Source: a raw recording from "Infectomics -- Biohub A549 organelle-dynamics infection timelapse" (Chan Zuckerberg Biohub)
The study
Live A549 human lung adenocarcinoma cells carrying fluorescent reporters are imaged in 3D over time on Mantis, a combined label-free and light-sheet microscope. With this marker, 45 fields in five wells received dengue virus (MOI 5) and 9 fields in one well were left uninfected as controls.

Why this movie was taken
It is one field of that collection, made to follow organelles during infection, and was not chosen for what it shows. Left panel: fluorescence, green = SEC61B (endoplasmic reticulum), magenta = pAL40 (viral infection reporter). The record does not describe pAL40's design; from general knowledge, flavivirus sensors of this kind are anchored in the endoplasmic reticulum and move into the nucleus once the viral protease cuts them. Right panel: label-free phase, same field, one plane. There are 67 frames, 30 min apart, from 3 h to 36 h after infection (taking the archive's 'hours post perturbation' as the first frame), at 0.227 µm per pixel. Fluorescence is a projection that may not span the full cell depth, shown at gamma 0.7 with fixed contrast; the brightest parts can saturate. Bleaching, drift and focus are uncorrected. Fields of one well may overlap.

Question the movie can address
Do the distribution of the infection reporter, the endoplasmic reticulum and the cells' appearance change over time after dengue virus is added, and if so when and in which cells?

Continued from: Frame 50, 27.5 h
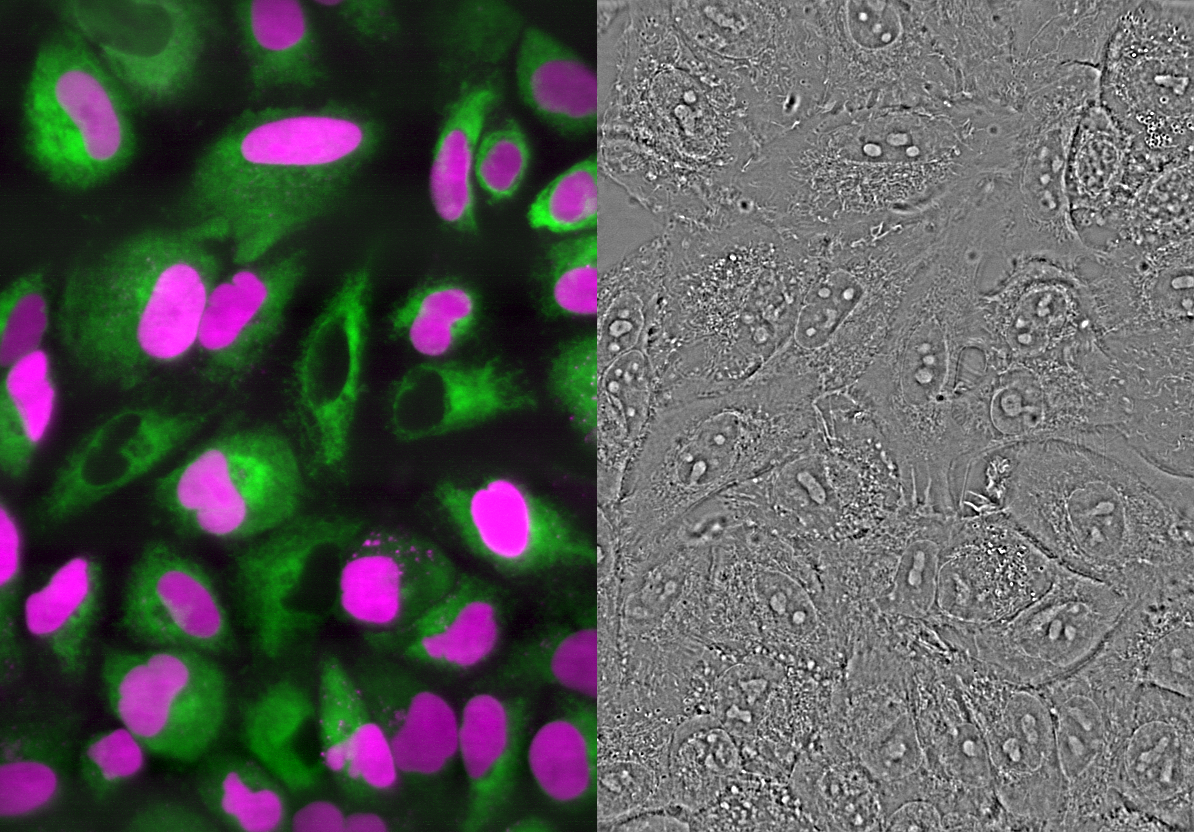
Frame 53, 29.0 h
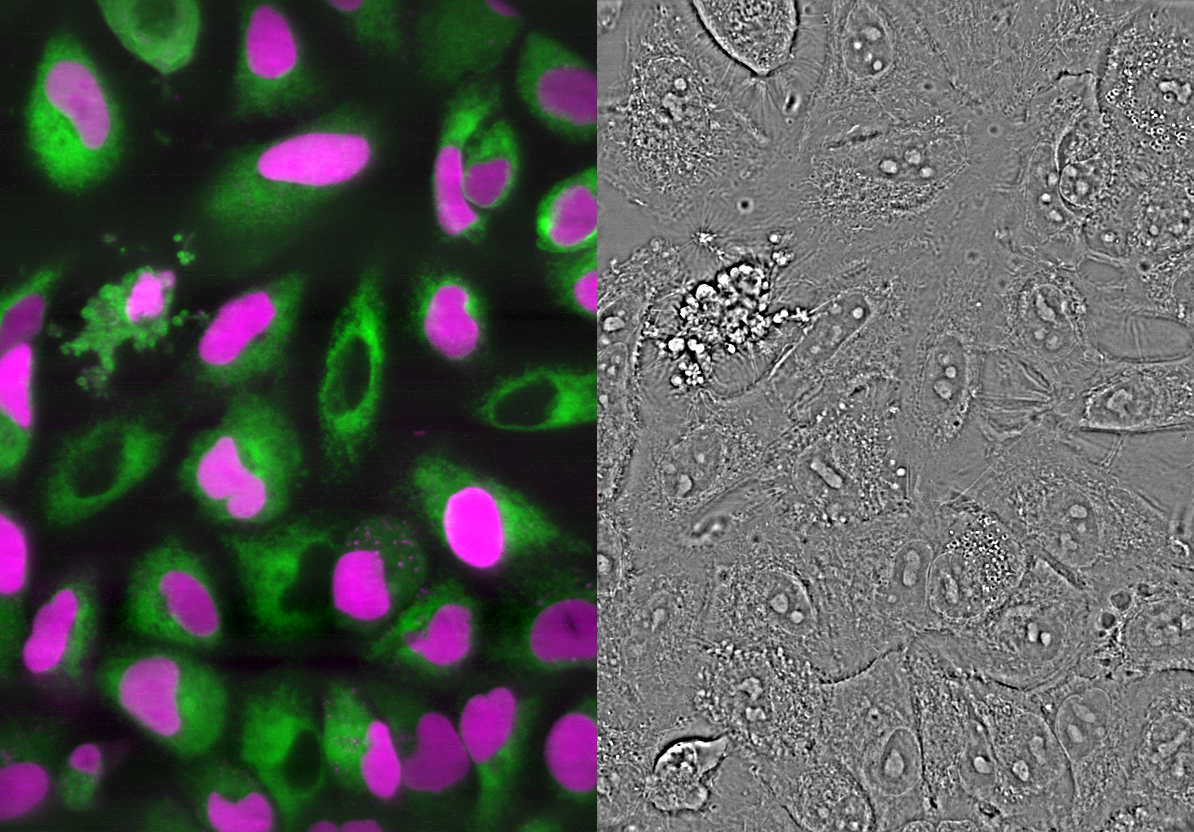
Reporter-positive cells now begin to die: a large upper-left cell collapses within the hour, the first clear death here. It is spread at 28.0 h; by 28.5 h its SEC61B-filled cytoplasm has drawn in behind sharp edges and its nucleus is creased. By 29.0 h it has shattered into SEC61B-containing blebs around a small, pAL40-rich nuclear remnant, which suggests apoptosis, perhaps with secondary lysis. The small lower-left cell with the often-lobed nucleus has also contracted, its nucleus abruptly shrunken and dimmer, so it is probably dying. Both carried nuclear sensor, and uninfected fields of this experiment show no such collapse around this time, which fits virus-induced death, but two cells cannot establish cause.

A left-edge cell floods its cytoplasm with pAL40 at 28.5 h while staying flat and keeping its nuclear outline and nucleoli, then regains a single filled nucleus by 29.0 h. Transient nuclear-envelope rupture and repair therefore fits better than mitosis, so sensor release in this movie does not always mean division.

The topmost pAL40-poor cell loses its nucleoli by 28.5 h and is rounded on retraction fibres at 29.0 h around an ER-poor centre, probably in mitosis, though the field edge cuts it off. Other pAL40-poor nuclei stay dark.

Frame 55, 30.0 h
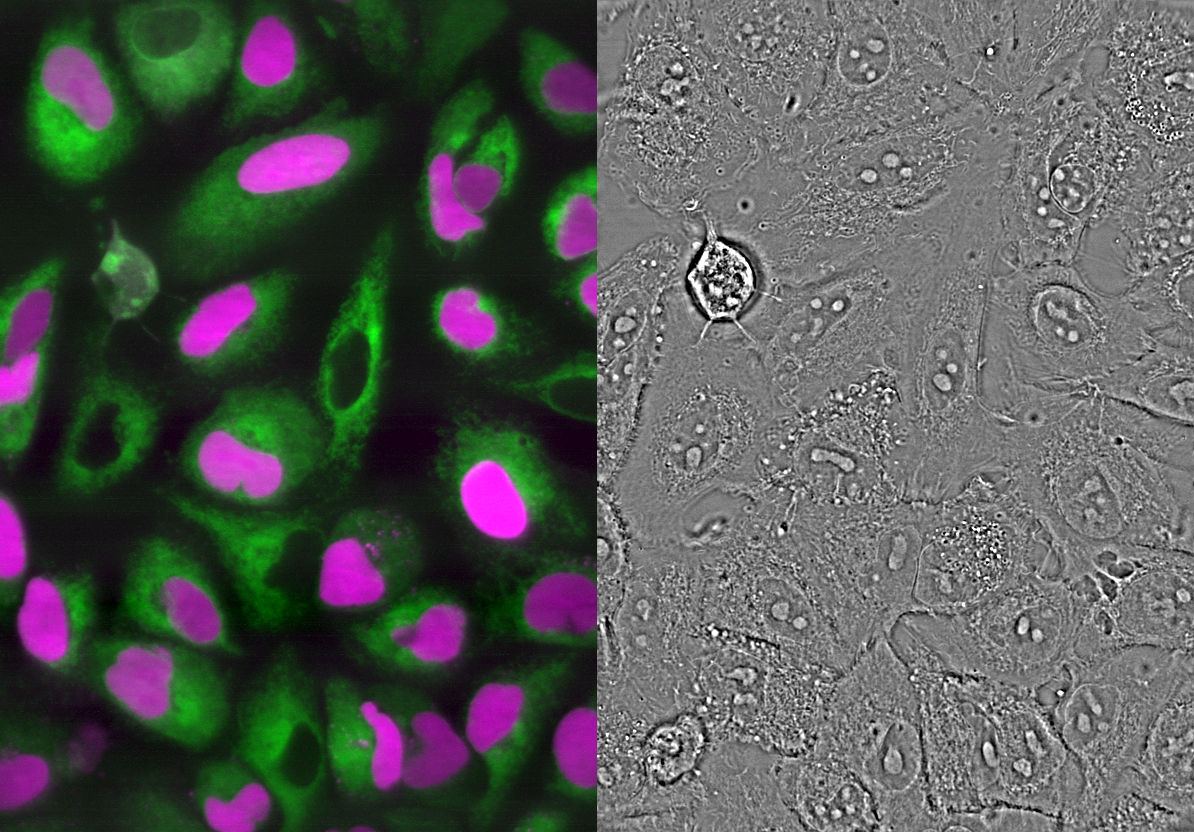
The two dying cells now lose the barriers that kept their contents apart, the late stage of the deaths noted at 29.0 h. The upper-left cell is still blebbing at 29.5 h around a shrinking pAL40-rich remnant. By 30.0 h its blebs are gone, leaving a small rounded body on fibres in which weak pAL40 is no longer confined to a nucleus. Nuclear breakdown followed by leakage, as in secondary necrosis after apoptosis, fits this best. The small lower-left cell goes further: it sheds blebs at 29.5 h and is nearly empty of both reporters by 30.0 h, while phase still shows a grainy corpse. That confirms its death and suggests plasma-membrane lysis.

Death does not spread to their neighbours within this hour. The topmost pAL40-poor cell respreads by 29.5 h with a much smaller dark nucleus holding many small nucleoli, which enlarge by 30.0 h. That is how nucleoli re-form after mitosis, so it has probably divided with its sister beyond the field. At upper right, one bright nucleus bends around its neighbour's rounder one, through either overlap or cell-in-cell enclosure. Other reporter-positive nuclei keep their pAL40, slightly dimmer.

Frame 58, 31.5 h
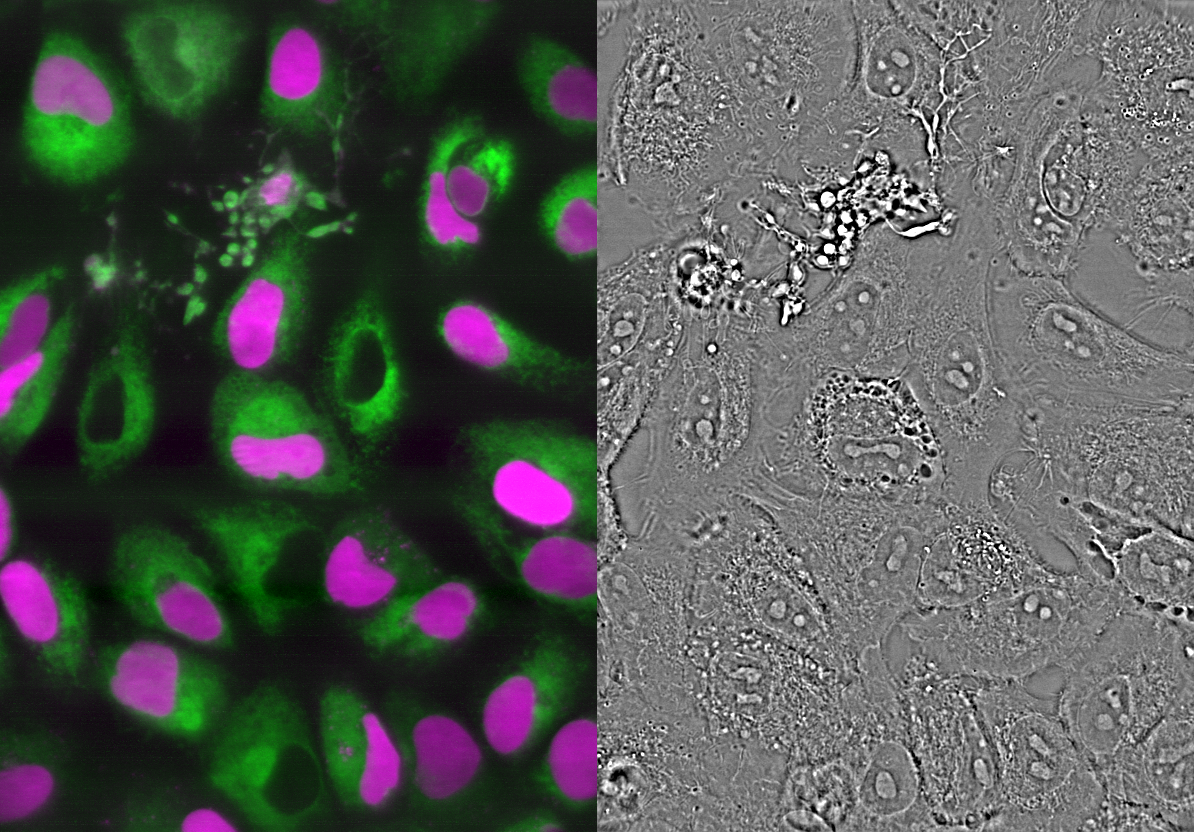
Cell death is now spreading among reporter-positive cells. The large undivided cell beside the upper-left corpse contracts by 30.5 h, its SEC61B-filled cytoplasm sharp-edged and its nucleus mottled. By 31.0 h it has broken into SEC61B-containing blebs and beaded strands around a shrunken, pAL40-rich nucleus, which dims by 31.5 h. This repeats the earlier sequence and favours apoptosis, probably with membrane leakage following. A bottom-edge cell with a lobed bright nucleus becomes a grainy body nearly empty of both reporters within half an hour, suggesting faster lysis.

All four dead cells carried nuclear pAL40, while pAL40-poor cells survive, and uninfected fields show no such corpses. That strengthens the link to infection, but most cells are reporter-positive. Proximity to the corpse may reflect chance or local signals.

The centre-left cell remains intact, but at 31.5 h vacuole- or droplet-like bodies ring its drawn-in cytoplasm in phase, possibly early stress. Its ER patch and nuclear sensor persist. Larger SEC61B-poor spaces open beside the nucleus of a reporter-positive cell at the right edge, either vacuoles or gaps in its thin cytoplasm. Elsewhere sensor remains near plateau.

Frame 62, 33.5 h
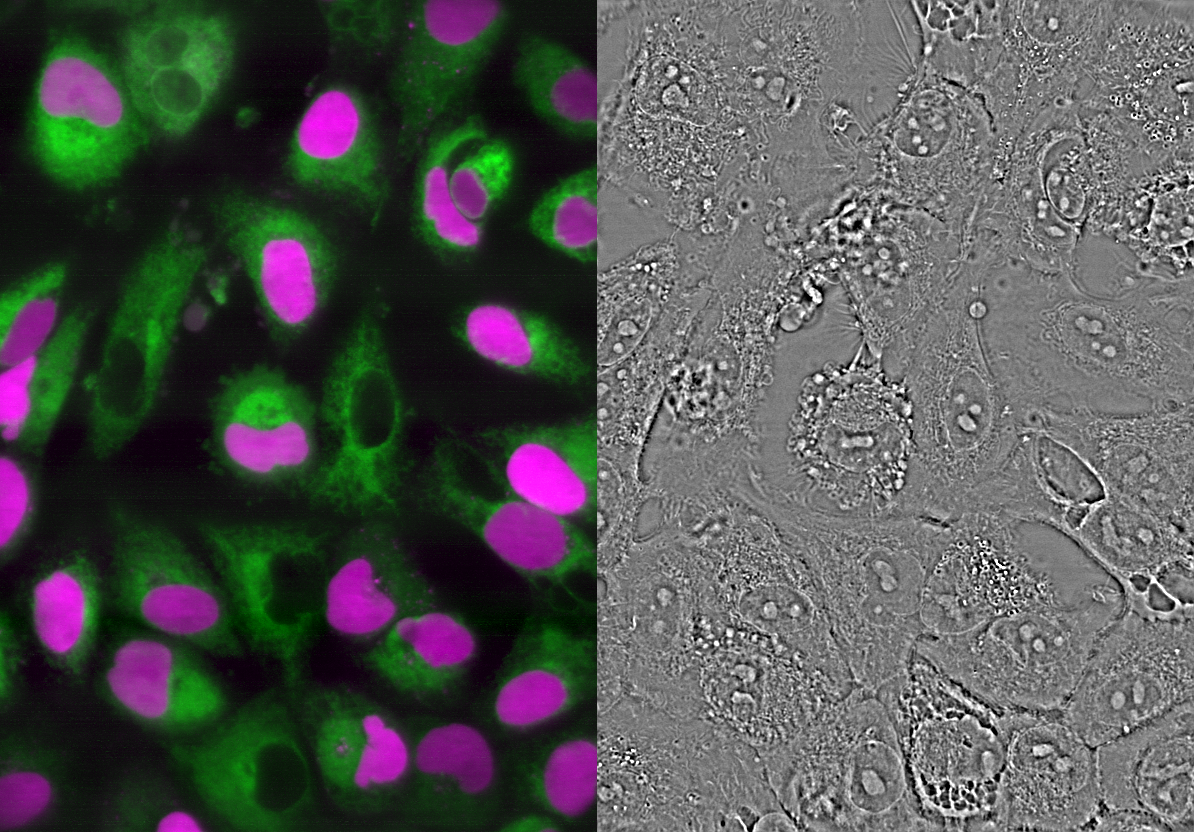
Several reporter-positive cells now show slower signs of stress than the abrupt collapses before. The centre-left cell withdraws steadily from its neighbours, leaving fibres and a scalloped, bleb-like edge. Its SEC61B-rich ER condenses above the nucleus around small SEC61B-free spots, while the nucleus keeps its pAL40 and a clear nucleolus; its membranes still hold, so this is not yet death. The bottom wedge-shaped, puncta-rich cell gains similar vacuole-like bodies around a drawn-in border by 33.0 h. At the right edge, SEC61B-poor spaces outlined by thin ER strands grow beside a filled nucleus, one becoming about as long as that nucleus. In Zika infection, ER-derived vacuoles can precede paraptosis-like death (PMC6971992), but here the spaces could also be macropinosomes or gaps in a thin cell.

The upper-left corpse loses nearly all confined pAL40 by 32.0 h and most SEC61B by 33.5 h, consistent with lysis. A bright neighbour moves up beneath the debris without dying.

At upper right, the bent nucleus still cups its rounder neighbour beside a SEC61B-poor gap, modestly favouring cell-in-cell enclosure. The topmost pAL40-poor cell shows two nuclear outlines, probably folding. Nuclei of pAL40-poor cells stay dark.

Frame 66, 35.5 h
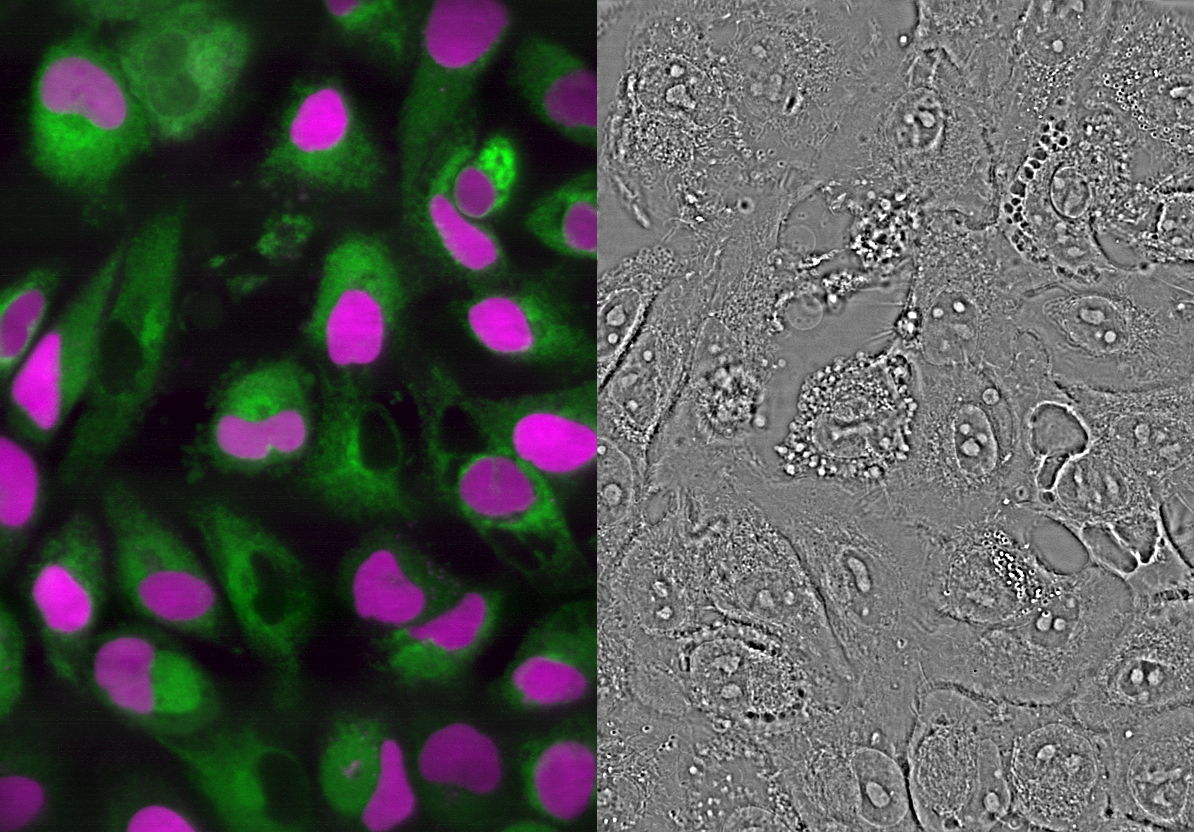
Stress-like changes in reporter-positive cells prove partly reversible, and no further cell clearly dies. The bottom wedge-shaped cell loses its ring of vacuole-like bodies between 34.5 and 35.5 h and smooths its border, although its nucleus is pressed into a narrow strip beside its ER. Similar bodies line a lower-left cell around 34.5-35.0 h and then fade, and others appear along the edge of the upper-right nested pair. They may be transient fluid-filled vacuoles, perhaps macropinosomes, or edge blebs. The large SEC61B-poor spaces in the right-edge cell do not reverse; they round up against its nucleus, which becomes grooved by 35.5 h.

Nuclear pAL40 dims by about a tenth across most positive cells, more than sensor signal does in uninfected fields over the same hours, so bleaching alone explains it poorly; reduced supply, dilution or turnover could contribute. The centre-left cell shares this dimming. Its blebbed margin persists and its condensed ER loosens, yet pAL40 remains nuclear, so its envelope still holds.

At upper right, the cupped nucleus straightens and slides away from its rounder neighbour, so cell-in-cell enclosure remains unproven. The bright cell beneath the corpse migrates toward the centre, nucleus leading and ER trailing. pAL40-poor nuclei stay dark; no mitosis is visible.

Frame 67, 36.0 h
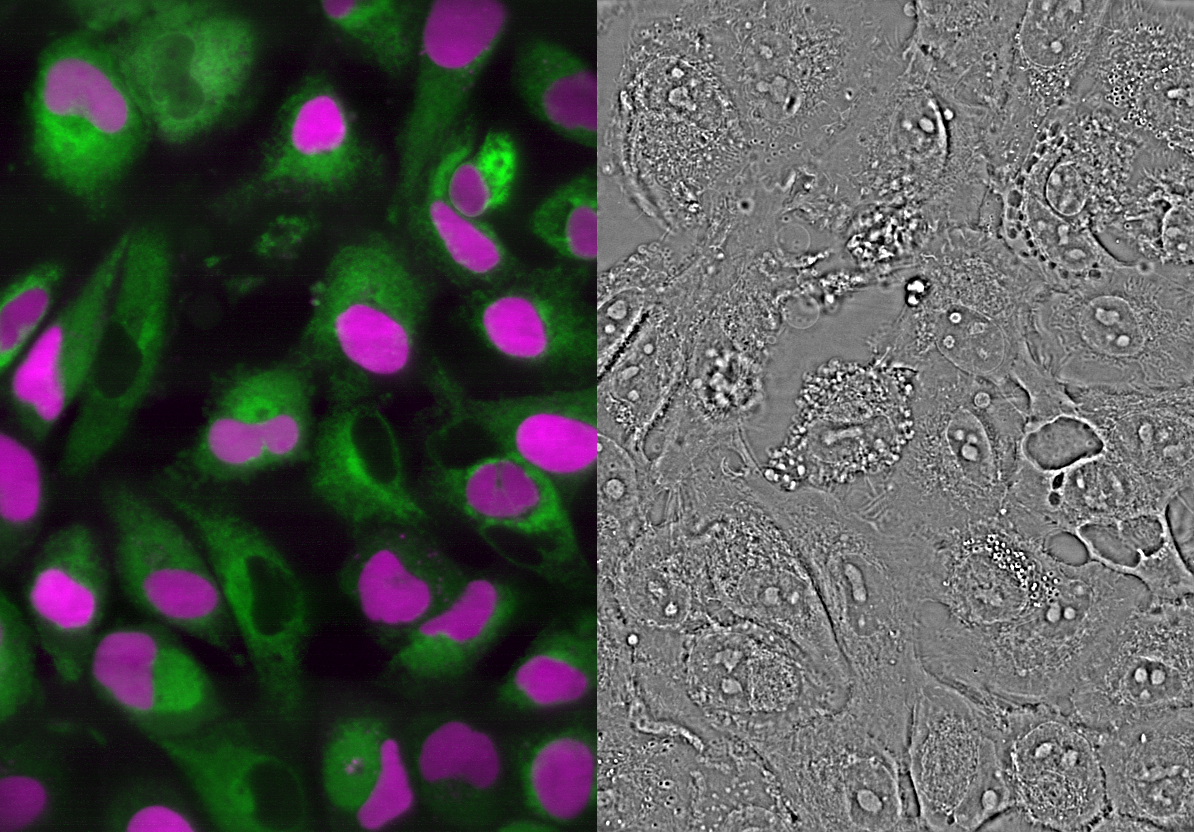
The culture ends with sensor still firmly nuclear but dimmer than at its plateau: the signal barely changes in this half hour, pAL40-poor nuclei stay dark, and no cell dies or divides. The vacuole-like bodies along the edge of the upper-right nested pair persist, a little smaller and spread along more of the margin, so their reversal is not shown. The right-edge cell still holds its large SEC61B-poor spaces, the biggest about 18 by 14 µm, beside a grooved nucleus. The centre-left cell keeps its blebbed margin, its ER around a small SEC61B-free spot and its pAL40-filled two-lobed nucleus: stressed, but with its nuclear barrier intact.

The bright cell beneath the corpse swings its nucleus toward the centre as it migrates. In the topmost pAL40-poor cell, the two nuclear outlines now look joined at a waist, which favours folding over two nuclei.

Across the movie, sensor relocation rose mainly between about 7 and 19 h, cell by cell, and clear deaths began near 28.5 h, only in reporter-positive cells. Uninfected fields show no comparable nuclear rise, very few dense ER patches and no such deaths, so infection is the likeliest cause, although no viral protein or RNA was stained.

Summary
Dengue translates its polyprotein at the ER, where the viral NS2B-NS3 protease helps cut it. If pAL40 is an ER-anchored sensor like the published one (PMC9640912), the same protease would free its reporter to enter the nucleus. At 3 h, SEC61B marked a fine ER mesh, and pAL40 lay mainly in haze and puncta, with weak signal in some nuclei. Nuclear pAL40 began rising near 7 h and climbed cell by cell as haze and puncta faded; late responders rose until about 19 h. Many nuclei dimmed after about 27 h but stayed filled. A few pAL40-poor cells kept dark nuclei throughout.

Cells migrated throughout, and reporter-positive cells divided until about 27 h. Each mitosis spread pAL40 through the cell, and daughters re-imported most of it in roughly half an hour. Nuclei were often lobed, and dense juxtanuclear ER patches formed, loosened and re-formed. From 28.5 h, reporter-positive cells began to die: four clear deaths by 31.5 h, blebbing or lysing. Other cells showed vacuole-like bodies, some reversible; at 36 h one cell remained blebbed and another held large SEC61B-poor spaces.

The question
Yes for the reporter and ER, and probably for late appearance. Clearly filled nuclei rose from about 2 at 3 h to 10 at 10.5 h and 25 at 19.5 h. A field in another infected well behaved alike (23 at 19.5 h), whereas three uninfected fields, all from one well, had 0 or 1. The rise in undivided cells, such as the haze-rich cell (2.5-fold between 14.5 and 19.5 h), is the best evidence for cleavage; dark nuclei in pAL40-poor cells are uninformative, because they lack sensor. Dense SEC61B patches averaged 14 per frame between 15 and 20.5 h, against fewer than one in uninfected fields, which agrees with perinuclear ER expansion reported for dengue (PMC9640912); single patches still move with cell shape. Deaths at 28.5–31.5 h had counterparts in the other infected field and none in the uninfected frames checked. Uninfected cells kept dividing to 36 h. Infection is therefore the likely cause, though no viral protein or RNA was stained and the brightest nuclei were saturated.

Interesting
1. Reporter-positive cells kept dividing for hours after the sensor rise, and both daughters inherited nuclear pAL40, but no reporter-positive division was seen after about 27 h, while uninfected cells still divided. Infection may pass through early divisions and later slow the cycle. Confidence is high for early division, low for the later slowing (one field) and for inherited infection. Test: track lineages in all fields, then stain for NS3 and double-stranded RNA.

2. At 28.5 h a flat left-edge cell released pAL40 into its cytoplasm while keeping its nuclear outline and nucleoli, and its nucleus had refilled by 29 h. This could be nuclear-envelope rupture and repair, perhaps related to the lobed nuclei. Confidence is moderate, from one event. Test: faster imaging with a chromatin marker and a rupture marker such as cGAS, with lamin staining, in infected and control cells.

3. All four clear deaths were in reporter-positive cells, and the second large collapse touched the first corpse. Infection could trigger apoptosis, or corpses could harm neighbours. Confidence is moderate for infection, low for neighbour effects: most cells were positive. Test: caspase and membrane-integrity dyes, protease inhibition, and spatial statistics across infected and control fields.

